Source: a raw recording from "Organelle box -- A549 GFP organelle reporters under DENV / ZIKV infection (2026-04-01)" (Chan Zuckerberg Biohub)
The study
Live A549 human lung adenocarcinoma cells, each well carrying one GFP-tagged organelle marker (SEC61B, TOMM20, EEA1 or CLTA), were imaged in 3D every 6 h, uninfected or infected with dengue or Zika virus.

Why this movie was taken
It is one of 16 Zika fields with the TOMM20 marker (wells B5, B6), collected alongside 17 dengue and 6 uninfected fields for comparison. This field is from Zika well B5. Left panel: GFP-tagged TOMM20, marking the mitochondrial outer membrane, as a maximum projection that may not span the full cell depth. Right panel: label-free phase of the same field, one plane, reconstructed from brightfield. Four frames, at 0, 6, 12 and 18 h after the first frame; filming began a few hours after virus was added, exact delay and dose not given. Spinning-disk confocal, 0.352 µm per pixel. Fluorescence has fixed contrast with gamma 0.7, and the brightest parts can saturate; bleaching, drift and focus are uncorrected. No channel reports which cells are infected, and cells can move, divide or detach unseen between frames. Fields of one well may overlap. The field was not chosen for what it shows.

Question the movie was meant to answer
Do the mitochondrial network and the cells' appearance change over 18 h in a Zika-infected well, and if so how and in which cells?

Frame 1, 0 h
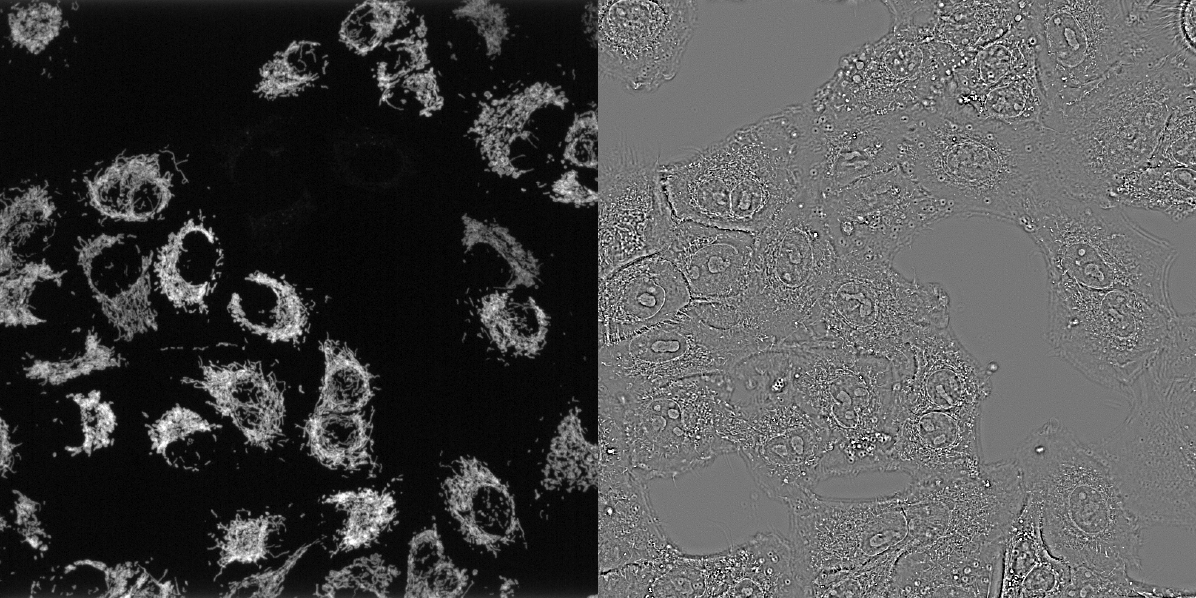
These A549 cells carry their mitochondria as branched tubules gathered around the nucleus, the state against which any effect of Zika will be judged. TOMM20, an import receptor in the outer membrane, outlines each organelle. In healthy cells, fusion by mitofusins and OPA1 balances fission by DRP1, while microtubule motors position the tubules. Zika replicates on ER membranes, which contact mitochondria, and the outer membrane also carries MAVS, which relays viral RNA sensing into interferon signalling. Zika fragments mitochondria in neural stem cells yet was reported to elongate them in Huh7 liver cells [PMC7785723], so either direction is plausible here.

Most cells look viable: they are spread and adherent, with clear nuclei and nucleoli, in a patchy monolayer. One rounded cell at the upper right corner is held by radial retraction fibres, as in mitosis, so the culture is probably still cycling. Networks already differ. Some cells have long, separable threads encircling the nucleus; others have short, dense tubules packed into a crescent on one side. Uninfected fields of this dataset show the same crescents at this time, so they are more likely ordinary cell polarity than early remodelling by the virus. Several spread cells in the upper centre have almost no TOMM20 signal yet look intact in phase, so they probably express little tagged protein rather than lacking mitochondria. Because infection began hours earlier, this is not a true uninfected baseline.

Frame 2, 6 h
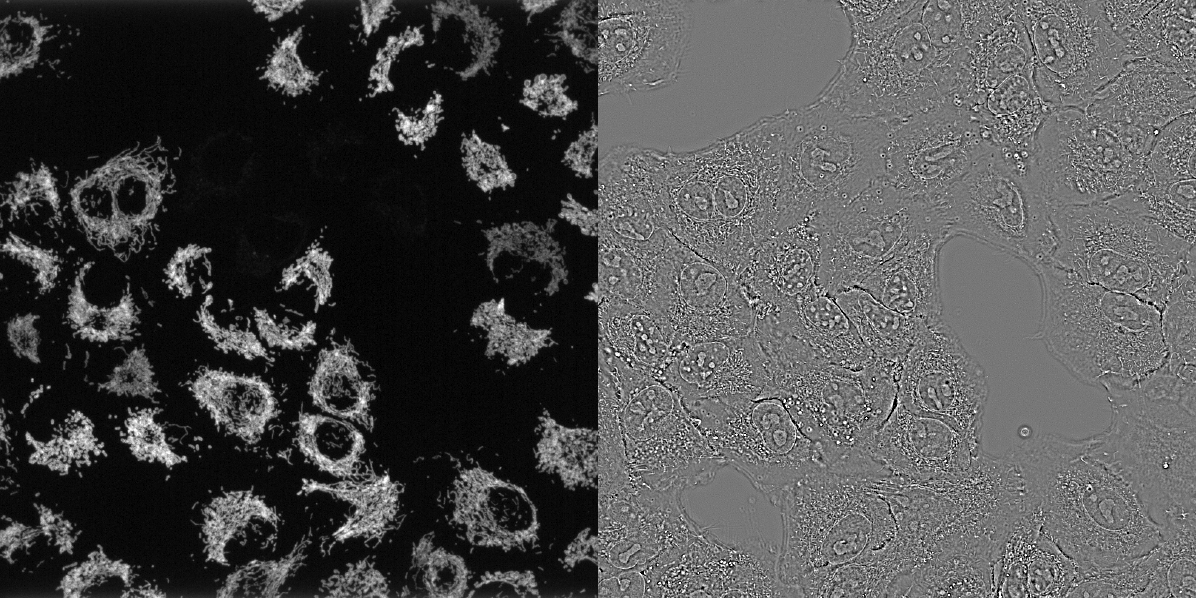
Cells are dividing, and mitochondrial networks diverge between neighbours rather than changing together. In the centre, where one ring-shaped and one crescent network enclosed two nuclei, four smaller crescents now lie beside four nuclei, each with many small, round nucleoli. Such nucleoli suit nuclei rebuilt after mitosis, so both cells probably divided and shared out their mitochondria, although the divisions themselves fell between images.

The cell with two nuclei at upper left, recognisable at both times, has loosened its compact network into long threads reaching outward, consistent with fusion keeping pace with fission and with transport along microtubules. In two cells at lower left, TOMM20 now outlines short, rounded, often separate mitochondria. Cells there already had short, dense tubules at 0 h, so if these are the same cells, fragmentation has advanced. More DRP1-driven fission, less fusion or swelling could each explain it; Zika infection is one possible trigger, but stress or preparation for mitosis could look similar.

Division and polarity account for the central crescents without viral remodelling of the ER. In other work on A549 cells, Zika replication sites were still spread evenly around the nucleus 16 h after infection and clustered on one side by 30 h [PMC13288479]. Cells have also spread, shrinking open gaps from about 17% to 12% of the field. They remain flat with intact nuclei, so there is no clear cytopathic effect yet.

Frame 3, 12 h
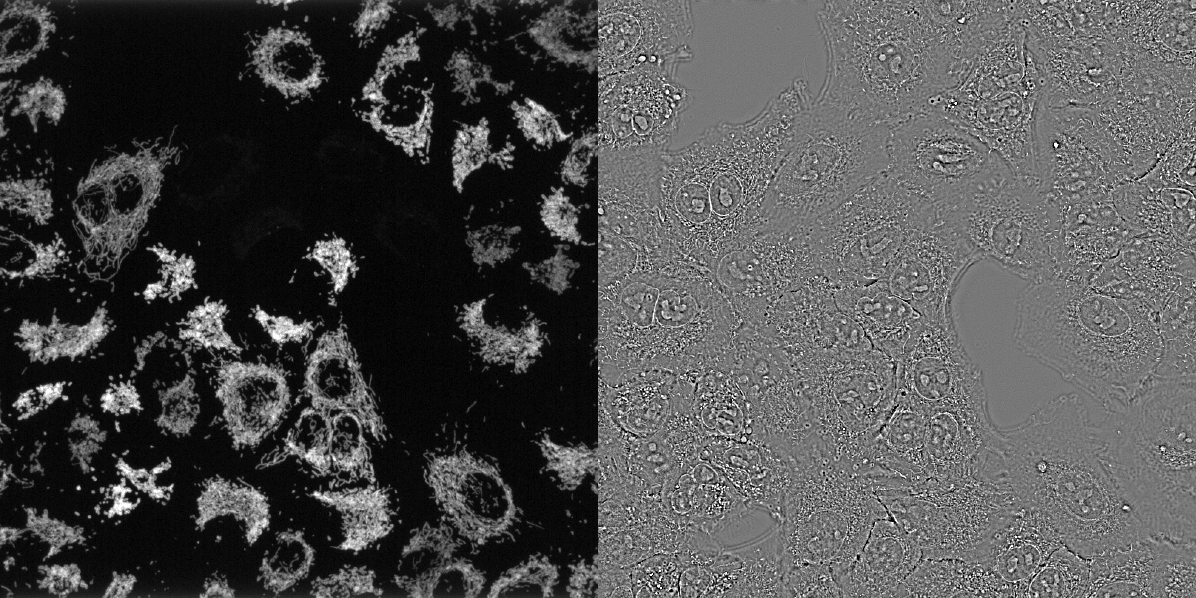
Mitochondria keep diverging by cell, with division again part of the reason. Where two lower-left cells held rounded mitochondria at 6 h, TOMM20 now marks about four smaller, compact clusters of short organelles, and phase shows about four small cells there, thicker and more granular than their neighbours. Those cells probably divided, since DRP1 fragments mitochondria for mitosis and shares them between daughters. That weakens, without excluding, Zika as the cause of the fragmentation; with 6 h gaps, neighbours moving in would look similar. Their compact, granular state could be the period before daughters respread, or early stress.

The binucleate cell at upper left has drawn its network into still longer threads, so fusion and outward transport continue to dominate there. Below centre, where one ring-shaped network stood, long tubules now surround two adjacent nuclei, either new daughters or one binucleate cell. These tubules show that a cell carrying paired nuclei need not keep its mitochondria fragmented. Elsewhere many crescents have contracted into dense clumps beside the nucleus. Uninfected fields of this dataset also hold dense clumps by this time, so crowding or smaller daughter cells could explain them without viral ER remodelling.

Cells have narrowed the gaps to about 6% of the field. Most remain flat, with visible nuclei, and no widespread cytopathic effect is evident.

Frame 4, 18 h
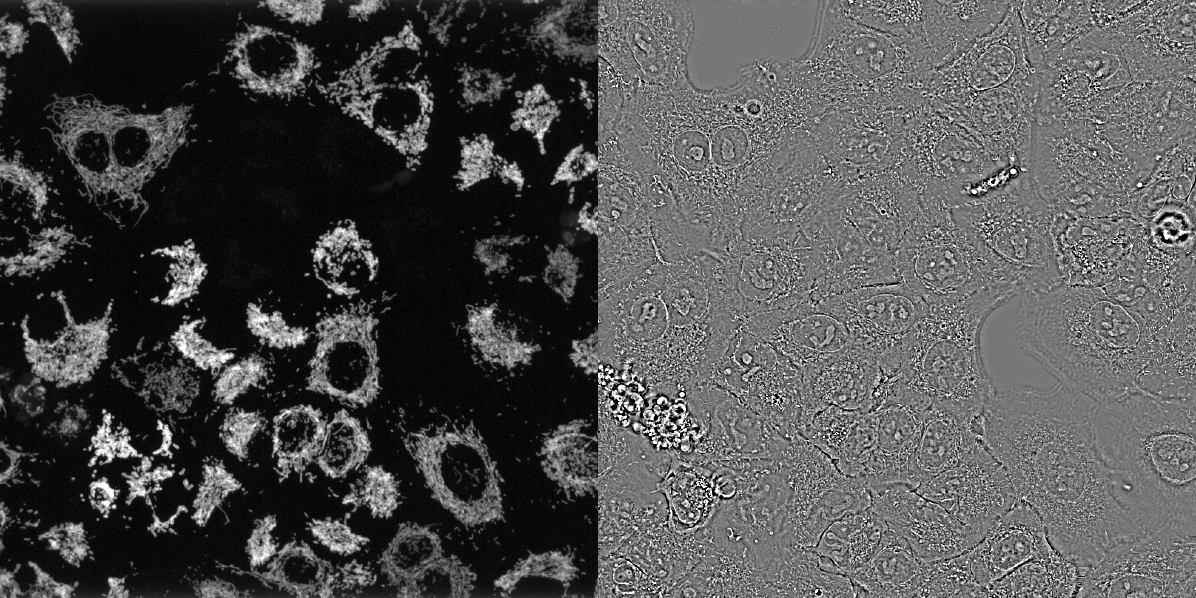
Cell damage has become visible locally, while most of the monolayer stays viable. At the left edge, a granular, heavily blebbed mass with only faint, blurred TOMM20 signal lies where a compact, granular cell with a bright mitochondrial cluster stood at 12 h. That cell probably died, though it could have moved and remains settled in its place. Just below, a contracted cell with blebs coincides with a small ring of rounded mitochondria. Fragmentation and blebbing fit apoptosis, but Zika-driven apoptosis in A549 cells was moderate and late in other work, around 48 h [PMC6912272], and infection is not shown here. A rounded body at the right edge carries only diffuse, blurred TOMM20 instead of separate mitochondria, so it is more likely a dying cell or remnant than a mitotic one. A granular strip near the upper centre looks like similar remains.

Elsewhere division continues. Left of the paired nuclei, two smaller clusters replace one ring-shaped network, and below them two broad crescents have given way to about four smaller clusters. Each paired nucleus now has its own mitochondrial ring, favouring two daughters over one binucleate cell. The upper-left binucleate cell keeps long threads. Several clumps of 12 h have reopened, and one network now encircles its nucleus with short, separate mitochondria, so clumping was not progressive. Neighbours have spread until gaps fill only about 3% of the field, so any cytopathic effect remains patchy.

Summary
A549 cells keep their mitochondria as a network set by fusion, DRP1-driven fission and transport along microtubules. Zika replicates on ER membranes that contact mitochondria, so infection could shift this balance. Here TOMM20 shows cells taking different paths while the culture grows. At 0 h networks already ranged from long threads around the nucleus to dense crescents beside it. Probable divisions followed in every interval: two central cells gave four small crescents by 6 h, and paired nuclei below centre at 12 h each had a mitochondrial ring by 18 h. From 6 to 18 h the upper-left binucleate cell extended and kept long tubules, and a spread cell at lower right also stayed threadlike, so fusion and transport probably remained effective there. At lower left, rounded, separate mitochondria appeared at 6 h, lay in smaller clusters within compact, granular cells at 12 h and remained fragmented at 18 h. Mitotic fragmentation normally reverses after division, so if this is one lineage, mitosis alone explains it poorly. Several crescents compacted by 12 h, and some reopened by 18 h. Spreading and division closed the gaps from about 17% to 3% of the field. By 18 h a blebbed mass and a contracted, blebbing cell marked local damage.

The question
Partly answered. Mitochondria and cell appearance do change, but cell by cell. Lower-left cells show fragmentation (6, 12 and 18 h), the binucleate cell shows elongation (0 to 18 h), and crescents change reversibly (12 versus 18 h). Phase shows a filling, mostly viable monolayer until patchy damage at the left and right edges at 18 h.

Comparison fields do not tie these changes to Zika. Across the whole field, the mean length of connected mitochondria fell from about 8.5 to 7.1 µm here, and from 8.7 to 7.8 and 8.5 to 8.2 µm in two uninfected fields. Free tubule ends rose by about a tenth here but hardly changed in another field of this well. The uninfected fields also close their gaps and contain crescents, clumps and an occasional blebbing cell. They come from one well and the sample is small, so an effect confined to some cells could be missed. No channel marks infection, filming began after virus was added, and 6 h gaps make many identities uncertain. Crowding, division and ordinary cell death remain alternatives.

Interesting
1. Persistent fragmentation lies close to the blebbing cell at 18 h, and the blebbed mass lies where a compact cell with short mitochondria stood at 12 h. Fragmentation might precede death, through infection or other stress. Confidence is low to moderate, because the cells cannot be followed securely, and Zika-driven apoptosis in A549 was reported late, around 48 h [PMC6912272]. Imaging every 10 minutes with a caspase reporter, then staining for Zika envelope or double-stranded RNA, would test order and cause.

2. The longest networks belong to well-spread cells, whereas crowded cells tend to hold short clumps, and an uninfected field shows the same contrast. Available area may set network extension, confounding any viral effect as gaps close. Confidence is moderate for the pattern, low for cause. Micropatterned islands of fixed area, with and without virus, would separate them.

3. Intact neighbours in the upper centre stay nearly TOMM20-negative for 18 h. Faint perinuclear signal outlines three such cells at 0 h and about five at 18 h, suggesting a low-expression state inherited through division, though cells could have moved in. Confidence is high for low signal, low for mechanism. MitoTracker with TOMM20 antibody would show whether their mitochondria are normal; sorting and genotyping would distinguish silencing from loss of the tag.

